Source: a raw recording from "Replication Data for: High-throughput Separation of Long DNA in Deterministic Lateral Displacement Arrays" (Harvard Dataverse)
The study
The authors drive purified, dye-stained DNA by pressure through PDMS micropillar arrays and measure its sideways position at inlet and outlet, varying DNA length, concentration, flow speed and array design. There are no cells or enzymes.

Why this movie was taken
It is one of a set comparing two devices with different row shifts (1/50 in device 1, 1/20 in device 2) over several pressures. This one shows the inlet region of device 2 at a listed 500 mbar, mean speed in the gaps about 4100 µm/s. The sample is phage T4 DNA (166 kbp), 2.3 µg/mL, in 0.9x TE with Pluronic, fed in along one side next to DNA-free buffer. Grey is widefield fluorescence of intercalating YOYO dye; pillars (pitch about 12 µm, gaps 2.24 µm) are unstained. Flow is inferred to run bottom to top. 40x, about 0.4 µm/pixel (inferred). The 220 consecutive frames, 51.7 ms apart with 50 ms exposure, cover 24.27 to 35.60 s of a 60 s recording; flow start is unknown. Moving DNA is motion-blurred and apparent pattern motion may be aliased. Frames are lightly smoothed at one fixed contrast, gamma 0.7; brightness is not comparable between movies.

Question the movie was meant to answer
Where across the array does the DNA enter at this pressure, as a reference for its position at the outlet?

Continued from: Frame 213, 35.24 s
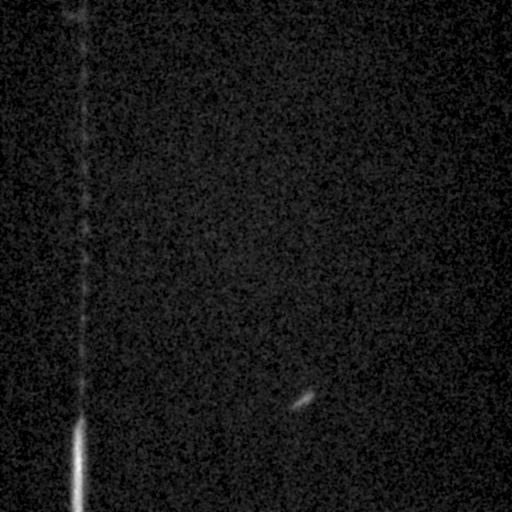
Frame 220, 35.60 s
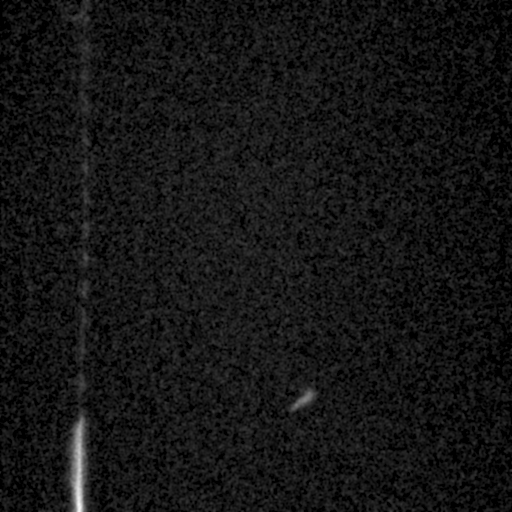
The DNA supply flickers to the end of the recording and finishes lean. The middle and far stream is down to about half at 35.29 s. The incoming band and the beads recover at 35.34 s, but the band is weak again at 35.39 s and the far rows follow one frame later; a partial recovery at 35.50 s precedes the final thinning. By 35.60 s the whole band is about three-quarters of its usual brightness and the beads are weak throughout.

The thinned band now has a narrow core with a broad dim shoulder away from the buffer, roughly the reverse of 35.24 s. Its tip still slants into the same gap, and over all 11 s the lane's centre wanders by only a tenth or so of a micrometre without drifting. The inlet reference therefore holds, although outlet displacement cannot be judged here.

The downstream hook is bright from 35.39 to 35.50 s, opening into a clear, pillar-sized U at 35.44 s while the stream is modest, and then fades. Some DNA is evidently taking the far side of that pillar, as zigzagging chains would; whether any pause there for a frame or two cannot be resolved. The isolated crescent stays anchored, as expected for adsorbed or snagged material.

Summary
Pressure carries YOYO-stained T4 DNA in a lane roughly 3 to 4 µm wide beside DNA-free buffer, and the lane narrows into one gap of the first pillar row. Inside, the stream breaks into beads at the pillar pitch, lying between rows, where DNA lingers before racing through the next gap.

The lane held from 24.27 to 35.60 s, its centre wandering by only about 0.1 µm, while the amount of DNA varied from frame to frame by about 12% in the incoming band and 23% in the array. These fluctuations have no memory beyond one frame, so there were no lasting rich or lean phases. The strongest surge was at 32.96 s; 26.91, 29.91 and 30.48 s were among the leanest frames. The array follows the band by about one frame, supporting the inferred flow direction. That lag implies roughly 1.2 mm/s in the approach and several-fold faster inside, crossing the visible rows in a fraction of an exposure.

The stream moved about 2–3 µm toward the buffer by mid-array, then straightened. The neighbouring pillar columns lean the same way, so most of the DNA stayed between the two columns it entered for about a dozen rows. One shift period is 20 rows, so this field cannot decide between bumping and zigzag motion. At the far end about one-sixth of the DNA signal passes on the far side of a pillar, into the next gap away from the buffer. Outlet sorting lies outside this movie.

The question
The movie largely answers this. DNA enters as one narrow stream near one side, always through the same gap, about 30 µm inside the edge of the field by the inferred scale. The frames at 24.27, 25.93 and 30.12 s show this with good supply, and those at 32.34 and 35.60 s with thinning supply. Uneven loading within the band does not change the gap used.

The pillars and the wall on the buffer side become faintly visible when the whole recording is averaged. The lane enters about 160 µm from that wall and roughly 20 µm from what is probably the opposite wall, between about the second and third of some 16 pillar columns. A transmitted-light image should confirm these distances. The outlet reference should be counted in pillar columns, because the drift in the early rows follows their lean. Only this pressure was seen.

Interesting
1. The DNA supply varies independently from frame to frame. Chance arrival of some tens of chains per exposure would suffice; clustering or poor mixing is not needed. The 2.3 µg/mL used is far below the concentrations at which collective DNA waves were studied in related pillar arrays (400 µg/mL λ DNA, about four times overlap; PMC10893274). Confidence: high for variation without memory, moderate for chance as the cause. Test: a faster camera, a dilution series and shorter DNA under the same pressure control; the relative fluctuation should fall as the square root of chain number.

2. A hook of DNA recurs around one downstream pillar on the side away from the buffer, opening into a U at 28.15 and 35.44 s. It is above background in nearly every frame, with little persistence from one to the next. This favours a minority of chains crossing into the next column in zigzag motion over DNA held on the pillar. Confidence: high for the site and the split path, moderate for mechanism. Test: short strobed exposures with pillars imaged in transmitted light, a field farther downstream, and other pressures.

3. An isolated crescent stays anchored at the mouth of a first-row gap far inside the buffer stream. Its brightness is steady and its shape varies no more than image noise, so it shows no detectable flexing. It may be a DNA tangle deposited before this excerpt; fluorescent debris is equally possible. Confidence: high that it is anchored, low for identity. Test: record start-up, reverse the flow, then apply DNase.

